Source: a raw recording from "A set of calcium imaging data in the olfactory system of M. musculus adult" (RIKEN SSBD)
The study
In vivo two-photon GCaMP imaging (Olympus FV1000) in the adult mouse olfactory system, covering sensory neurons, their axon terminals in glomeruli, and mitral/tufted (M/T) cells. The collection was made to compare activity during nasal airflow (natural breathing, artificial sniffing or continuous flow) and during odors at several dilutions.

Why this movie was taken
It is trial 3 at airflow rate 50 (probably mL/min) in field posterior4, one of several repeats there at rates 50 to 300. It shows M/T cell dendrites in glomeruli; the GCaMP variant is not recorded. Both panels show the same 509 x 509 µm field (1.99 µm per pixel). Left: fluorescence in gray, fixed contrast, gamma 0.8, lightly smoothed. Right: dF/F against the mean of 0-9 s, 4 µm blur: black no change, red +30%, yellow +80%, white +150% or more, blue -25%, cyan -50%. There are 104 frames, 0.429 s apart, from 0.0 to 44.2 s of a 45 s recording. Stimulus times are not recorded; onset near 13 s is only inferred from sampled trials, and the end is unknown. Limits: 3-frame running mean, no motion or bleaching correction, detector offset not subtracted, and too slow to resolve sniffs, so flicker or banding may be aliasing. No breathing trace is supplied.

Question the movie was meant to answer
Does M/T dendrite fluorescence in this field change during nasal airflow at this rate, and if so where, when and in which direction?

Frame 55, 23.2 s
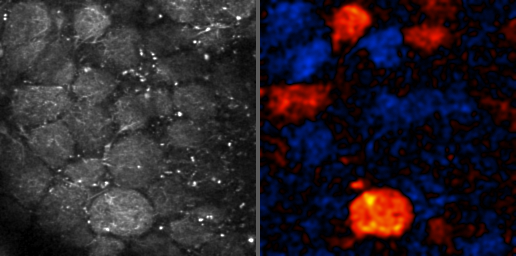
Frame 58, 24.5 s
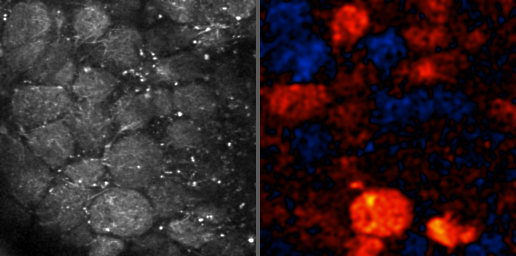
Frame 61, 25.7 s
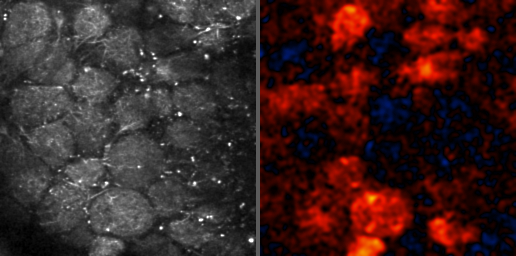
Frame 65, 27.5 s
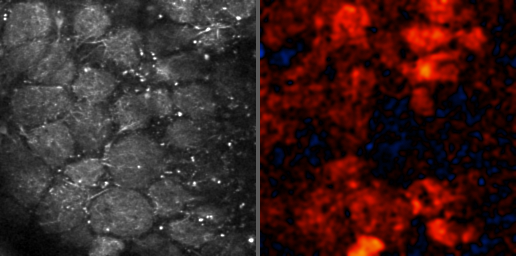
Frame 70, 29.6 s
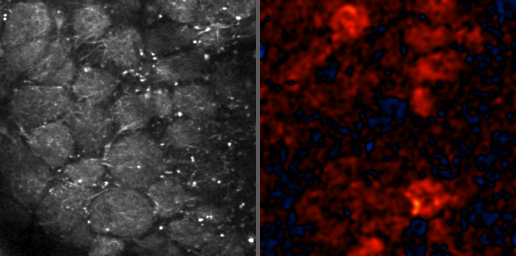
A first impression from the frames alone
A second, partly different map appears near 24 s, including tufts little driven at onset. Seen: from 23.6 s the edge responder rises first, followed by the small edge glomerulus and the dendrite fan by 24.5-24.9 s, then the ring-like neighbour by 27.5 s, while the large glomerulus declines. Several of these were quiet or suppressed at onset. The notes report that the start repeats in other trials. Inference: glomeruli may separately report the start, presence and end of airflow, or some may rebound when inhibition lifts. The background predicts an airflow response but not a distinct off map.

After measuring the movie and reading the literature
A second glomerular map appears as airflow probably ends
About ten seconds after nasal airflow switches on one set of glomeruli in a mouse's olfactory bulb, a second, partly different set brightens at the same time in all six recordings of this one field, most likely because the airflow has stopped.

Mitral and tufted (M/T) cells carry the olfactory bulb's output, and their dendrites fill glomeruli. Airflow through the nose excites some glomeruli in this field near 13 s. The first reader noticed that another group lights up about ten seconds later. The decisive test, changing the airflow's duration with valve and breathing logs, cannot be run on these data, so the cause is inferred.

The observation holds. The small edge glomerulus rises from -9% to +69%, the dendrite fan from +2% to +66%, the lower-edge responder from +2% to +43%, and the ring-like neighbour from -9% to +24%, while the large glomerulus declines. Small edge and fan beat their own largest baseline or late fluctuation in 6 of 6 movies, lower edge and ring in 5 of 6. The reported order holds in this movie, but only the ring's lag is well resolved. Motion, clipping and saturation are too small to explain it, and the 3-frame mean can blur timing but not create it.

Offset maps correlate at 0.90-0.94 among the five movies at rates 50-100, but only 0.39-0.53 with the one at 300, where the lower edge fails to re-rise. All movies come from one field. In the 300 movie, two glomeruli that had stayed bright fall at the same moment. With the 10.2 s interval, this makes the end of a roughly 10 s stimulus the best explanation (85%).

The mechanism is open. Many glomeruli are suppressed during airflow and then recover. Yet overshoot does not grow with suppression depth, in any of six movies, which argues against simple proportional rebound, not against all inhibition. Sensory OFF drive, or breathing and residual odour returning when forced flow ends, remain possible. Strictly separate start and end channels are not supported: the lower edge reports both, and 16 of 88 offset blocks were strongly onset-driven, against 65 that were flat at onset.

The record contains no paper. The likely source, Iwata et al. 2017, could not be opened, and its Figure 1E may plot this. The nearest paper read, PMC13066794, already shows separate, anticorrelated OFF maps in mouse M/T glomeruli after odours; PMC3578271 verified OFF cells by varying odour duration. What I did not find in print is the same after nasal airflow. It is a repeatable new case of a known kind, in one field, of moderate interest. Whether the air carried any odour is unknown.

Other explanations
1) Late response at fixed delay from onset (0.06). For: timing identical in 6/6, duration never varied. Against: simultaneous collapse of sustained drive, in one movie only (300_2, two glomeruli).

2) A second programmed stimulus, or breathing-driven flow or residual odour returning when forced flow stops (0.2 as a contributor; overlaps with OFF). For: no logs; lower edge is re-excited briefly, like a small second onset. Against: nothing decisive.

3) Rebound from lateral inhibition as the main cause (0.3). For: offset maps are anticorrelated with sustained maps (-0.70 to -0.87 within movies, inflated by overlapping windows; -0.60 between movies); 4-8 of 12-15 suppressed ROIs overshoot by >0.05 in each movie. Against: overshoot does not grow with dip depth.

4) Sensory-neuron OFF drive or pressure change (0.25). Not testable: no sensory-terminal movie of this field.

5) Motion, focus or blood flow (0.03). Against: shift simulation, puncta, opposite-sign neighbouring glomeruli, quiet centre, repeatability. Blood flow is not directly excluded; puncta are less steady at 300 (-8 to -11%).

6) Display, averaging or excerpting (<0.01). Present in the gray panel; a 3-frame mean blurs timing by about 0.4 s but cannot create a rise lasting several seconds; all 104 frames were used.

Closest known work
Nearest: PMC13066794 (passages opened), Conserved post-odor dynamics in mice and locusts. Same: two-photon imaging of mouse M/T glomerular dendrites; nearly mutually exclusive, anticorrelated, persistent ON and OFF patterns, rebound after suppression. Differs: odours, awake mice, 5 s pulses. What is left as new: the same kind of OFF map with nasal airflow as the stated stimulus.

PMC3578271 (passages opened): 2% of odour-responding glomerular regions had OFF responses; duration tests in juxtaglomerular cells proved they followed offset. That control is missing here.

PMC4219419 (passages opened): occasional mitral off-responses, none in almost 1000 external tufted cell-odour pairs.

PMC3027679 (passages opened): rat, imposed nasal flow; deodorized air alone patterns M/T firing. No OFF map in passages read.

PMC6597857 (passages opened): clean-air inhalation excites or suppresses some tufted cells; no sustained-flow offset in passages read.

PMC6397952 (passages opened): M/T cells selective for concentration decrements.

PMC8691435 (word search only; abstract): clean-air pulses activate honey bee glomeruli; no offset passage found.

Iwata et al. 2017: not opened.

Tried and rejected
Measurements against the reading, all reported:
- Lower edge does not re-rise at 300 (-0.05), and the 300 offset map matches the rest only at r = 0.39-0.53.
- Ring rise in 50_4 is within its own fluctuations (0.15 versus 0.23).
- 16 of 88 offset blocks were strongly onset-driven, so the maps are not disjoint; 36% of onset-driven tiles stay above 0.15 at offset, partly lingering decay, versus 15% of quiet tiles.
- Small edge precedes fan in 5/6, not 6/6.
- Step-map agreement is already 0.71-0.79 at 20-23 s because onset responses are still decaying; the 24.45 s value is a local maximum, not an isolated peak.
- Baseline maps correlate between some movies (up to 0.69), so SD multiples are rough; I used own-window maxima instead.
- Within-movie off-versus-sustained anticorrelation rejected as proof of rebound (overlapping windows).
- Across six movies, deeper dip goes with smaller overshoot for small edge (r = 0.85) and fan (0.72), but the shared baseline inflates this, so no weight is placed on it.
- Whole-field brightness, drift, clipping, saturation: rejected.

